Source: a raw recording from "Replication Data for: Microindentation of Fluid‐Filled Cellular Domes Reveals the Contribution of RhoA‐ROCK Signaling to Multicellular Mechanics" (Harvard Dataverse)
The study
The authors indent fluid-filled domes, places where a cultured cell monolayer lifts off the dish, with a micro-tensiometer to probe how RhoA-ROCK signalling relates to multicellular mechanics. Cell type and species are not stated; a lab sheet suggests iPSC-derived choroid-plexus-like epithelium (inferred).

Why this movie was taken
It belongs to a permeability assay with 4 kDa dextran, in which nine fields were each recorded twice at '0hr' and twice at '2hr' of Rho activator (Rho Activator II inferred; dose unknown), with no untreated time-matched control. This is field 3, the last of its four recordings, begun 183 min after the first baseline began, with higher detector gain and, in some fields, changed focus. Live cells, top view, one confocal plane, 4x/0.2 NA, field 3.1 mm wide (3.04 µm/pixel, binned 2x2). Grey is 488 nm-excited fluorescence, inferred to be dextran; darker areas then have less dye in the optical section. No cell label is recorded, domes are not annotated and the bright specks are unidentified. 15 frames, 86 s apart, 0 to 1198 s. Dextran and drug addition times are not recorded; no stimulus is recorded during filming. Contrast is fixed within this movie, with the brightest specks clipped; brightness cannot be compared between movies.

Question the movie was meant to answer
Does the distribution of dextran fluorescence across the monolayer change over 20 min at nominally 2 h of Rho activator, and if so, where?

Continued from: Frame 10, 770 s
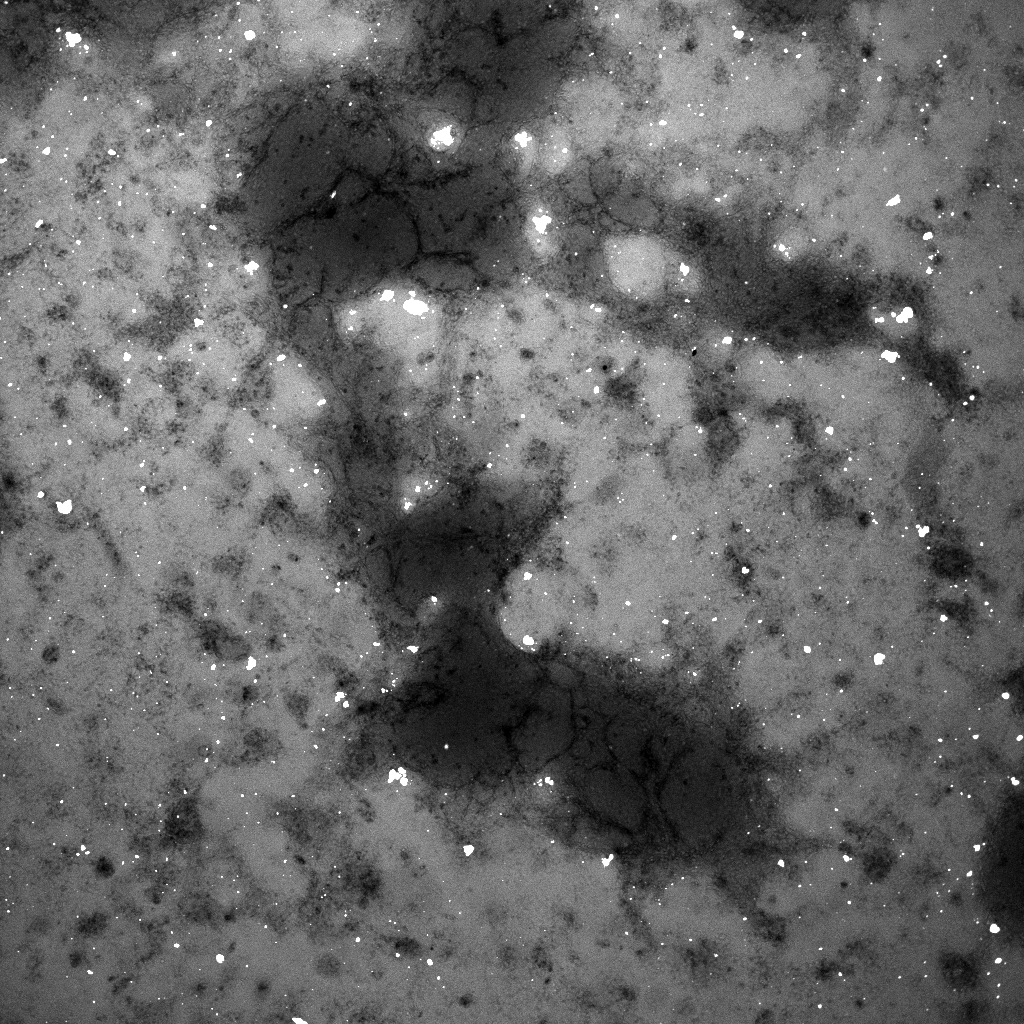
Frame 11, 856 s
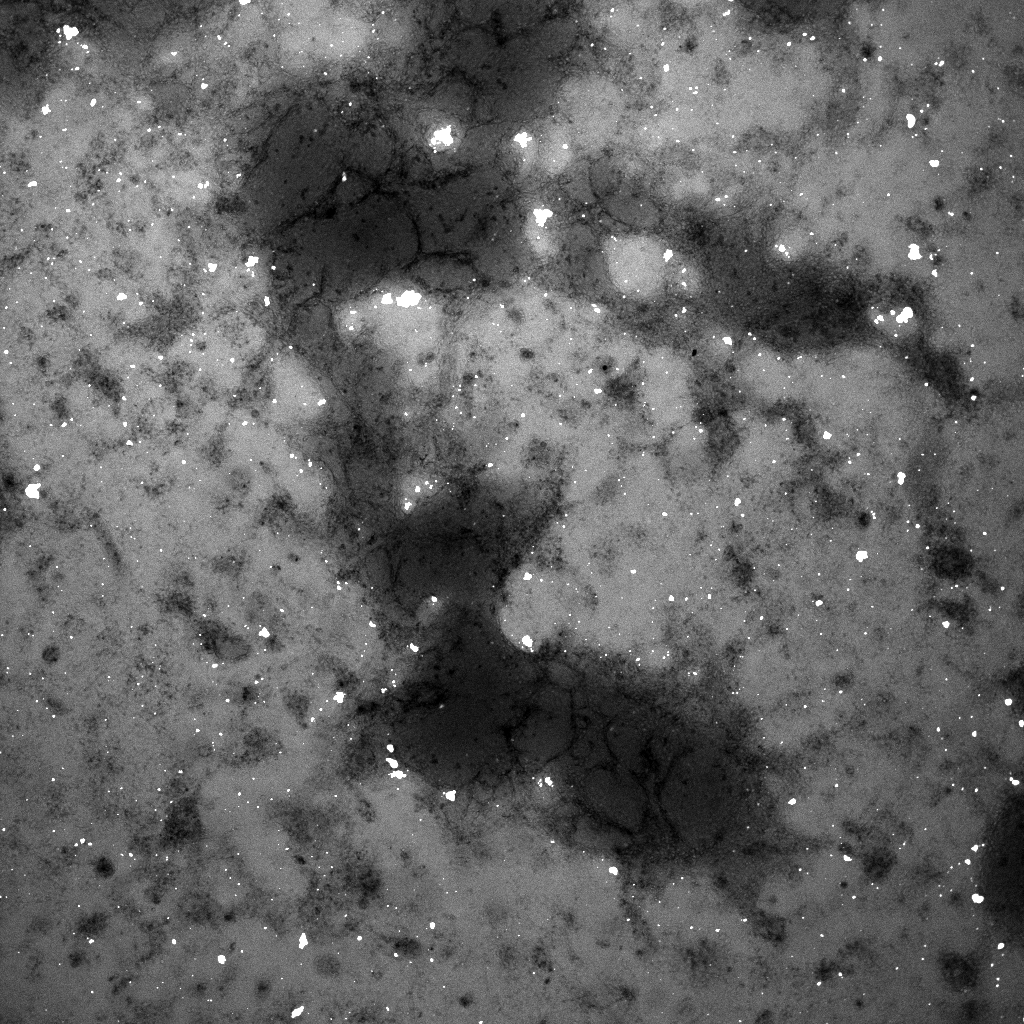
The cell sheet keeps its borders with no dome collapse, and the left-hand compartment of the lower dye-poor territory holds its slow gain, about 12% above its start.

The medium keeps flowing unevenly. Probable matches cover about 145–320 µm on the right (1.7–3.7 µm/s) but only about 100 µm on the left. The clump that slid along the right-hand dye-poor territory has left its border, and a similar one lies about 330 µm downstream, past that territory's narrow end. If they are the same, it was only delayed, which fits deflection around raised tissue but also passage over a low strip, so my case for relief there remains thin.

Beside the lower dye-poor territory, a clump opens into a short chain along the flow while one end stays put. It is probably a loose aggregate snagged at the tissue edge and drawn out by the current. The two captured pieces in the pocket below the central dark territory come back together, as expected of sheltered, loose material.

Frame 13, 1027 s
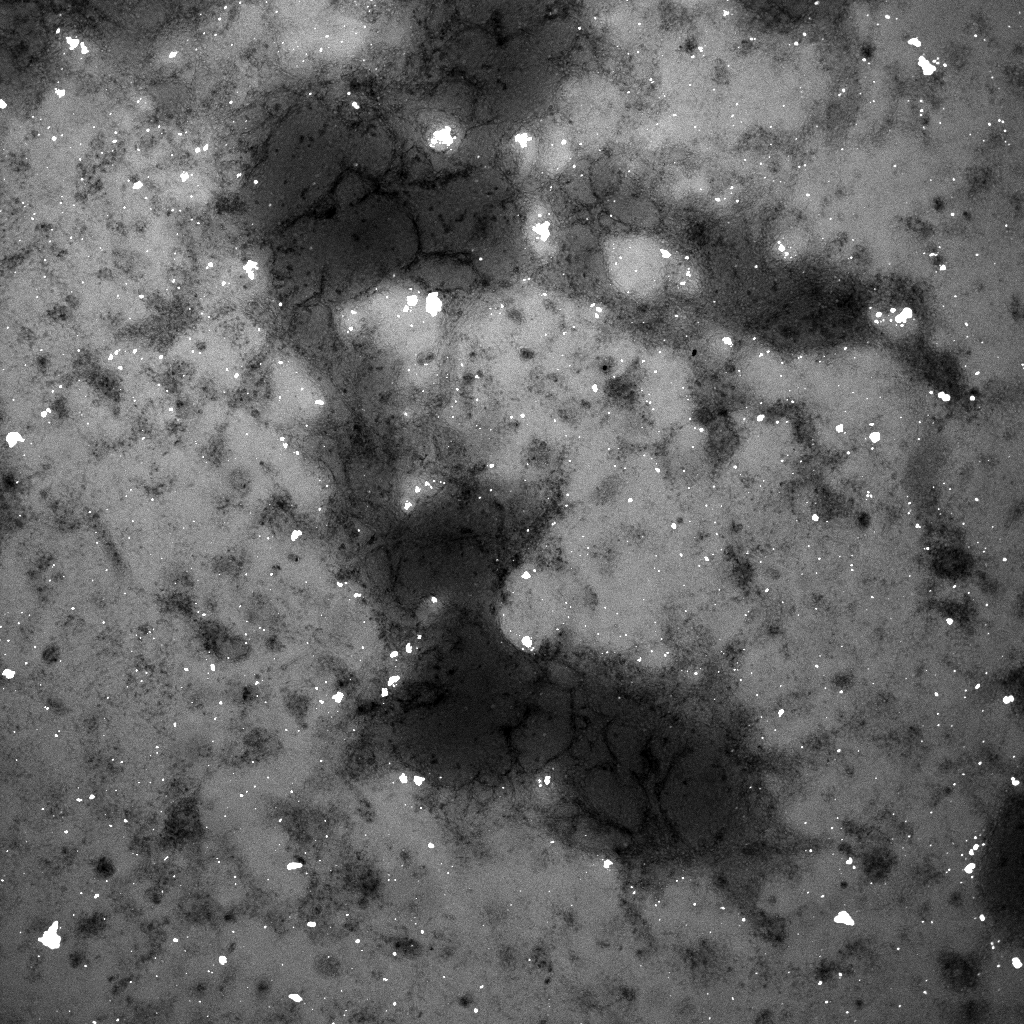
The cell sheet keeps its territories, ridges and pockets across another 171 s, with no dome collapse. The left-hand compartment of the lower dye-poor territory keeps its gain but adds little in this interval, so any entry of dye there has slowed or is too small to resolve.

The medium shears the snagged aggregate beside the lower dye-poor territory until it breaks. Its downstream part probably detaches in the first half and travels about 100, then 150 µm along the territory's edge, while the anchored end stays put. A clump from nearby seems to lodge beside that end, so this rim probably offers a real hold, by adhesion or relief. Out in the dye-rich area to the left, another clump moves about 200 µm, then stalls at a small dark spot, perhaps caught on cells there.

The flow has not stopped everywhere: a probable match at the far right speeds from about 220 to 340 µm per interval, while others slow. In the pocket below the central dark territory, the captured pieces part again without leaving, so their reunion was not lasting adhesion.

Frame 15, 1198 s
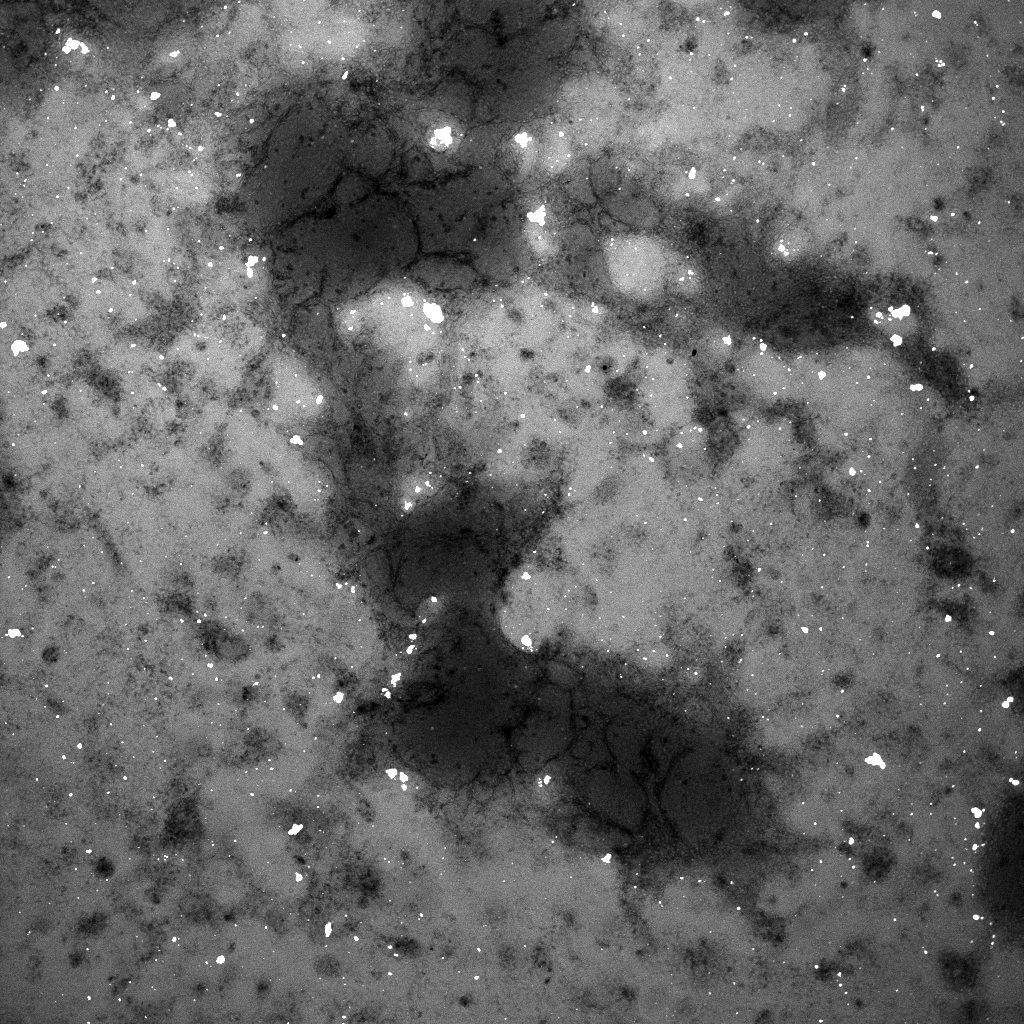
The cell sheet ends the 20 min with its borders intact, but one compartment has changed. The left-hand part of the lower dye-poor territory, roughly half a millimetre across, finishes about 15% brighter than it began. The strip beyond its dividing ridge gained about a third as much, and most of the other dye-poor compartments changed by no more than about 3%. Because the ridges stay sharp and in place, the likeliest reading is a slow leak of dextran into sealed fluid under this one stretch of cells; gradual lowering of the raised tissue could look alike. RhoA-ROCK tension could loosen junctions in this way, but with no untreated control the cause is open.

The medium still flows: one large clump near the lower right travels about 220, then 270 µm (2.6–3.1 µm/s). The clump that stalled at the small dark spot leaves it, so the cells held it only briefly, but another probably travels about 150 µm to that spot and then stays. This favours local relief or stickiness. The anchored aggregate beside the lower territory stays put. In the pocket below the central territory, the captured pieces meet and part again, consistent with a sheltered hollow.

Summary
This cultured epithelial sheet, probably choroid-plexus-like, should separate apical medium from fluid trapped beneath it. Tight junctions hold that fluid in domes and slow 4 kDa dextran, while RhoA-ROCK can tense the junctional actin belt and, if strong, open the seal. From 0 to 1198 s the sheet kept its form: dye-poor territories up to about a millimetre long, their branching dark ridges and rounded dye-rich pockets held their borders. The same territories stand in this field's baseline nearly three hours earlier, so they predate the late Rho period. Raised tissue or sealed fluid probably displaces dye there, since an unconfined dextran gradient would blur within minutes. Within this fixed layout one ridge-bounded compartment, the left-hand part of the lower territory, slowly brightened by about 15%.

The medium above kept moving. Clumps drifted mostly in one direction at about 1.5–4 µm/s, occasionally faster, probably by convection. One probably crossed the right-hand territory by 513 s; another slid along its border at 770 s. A small dark body, probably a floating cell cluster, drifted, paused at 342 s, then moved on and reached the field's edge by 513 s. An aggregate at the lower territory's edge stretched at 856 s and broke by 1027 s.

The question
The layout of dextran did not change over these 20 min, but its amount did in one place. The lower territory's left-hand compartment, roughly half a millimetre across, gained signal almost steadily: about 5% by 342 s, 9% by 685 s and 15% by 1198 s, after removing brightness changes shared by the field. The strip beyond its ridge gained about a third as much, and most of the other dye-poor compartments changed by no more than about 3%. There was no dome collapse and no advancing front. Slow leakage into sealed fluid under these cells fits best; slight lowering of the tissue is the main alternative.

The movie answers the descriptive question, with the percentages approximate because the detector's zero level and out-of-focus light are unknown. It cannot show what Rho activation did: there is no untreated control and changes may precede filming. In field 2 of the same late run one dye-poor compartment also rose, by about 10%, while another fell by about 6%, and field 4's large territory stayed flat, so the behaviour is local rather than general. With domes unannotated and one optical plane, dye-poor areas cannot be assigned to domes.

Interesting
1. The brightening stops largely at the dark ridges, which persist throughout. They could be seams where the sheet is held down between neighbouring lifted areas, each with its own seal, or simply folds. Confident of the local rise, moderately of a leak, less of the ridges' identity. Test: z-stacks with a membrane dye and high-NA ZO-1 and F-actin imaging, with and without ROCK inhibition, and a larger dextran that should stay out.

2. Clumps in several dye-rich pockets turned, split and rejoined without leaving, notably below the central territory from 513 to 1198 s. The pockets could be hollows open to the medium, or the clumps could be tethered to cells. Moderately confident of retention, less so of cause. Test: z-stacks with inert beads, with flow reversed.

3. Clumps lodged at certain tissue rims, and two in turn stopped at the same small dark spot between 941 and 1198 s. These places may be sticky or raised. Low confidence in either. Test: viability dyes, fast imaging, and coated versus inert beads.

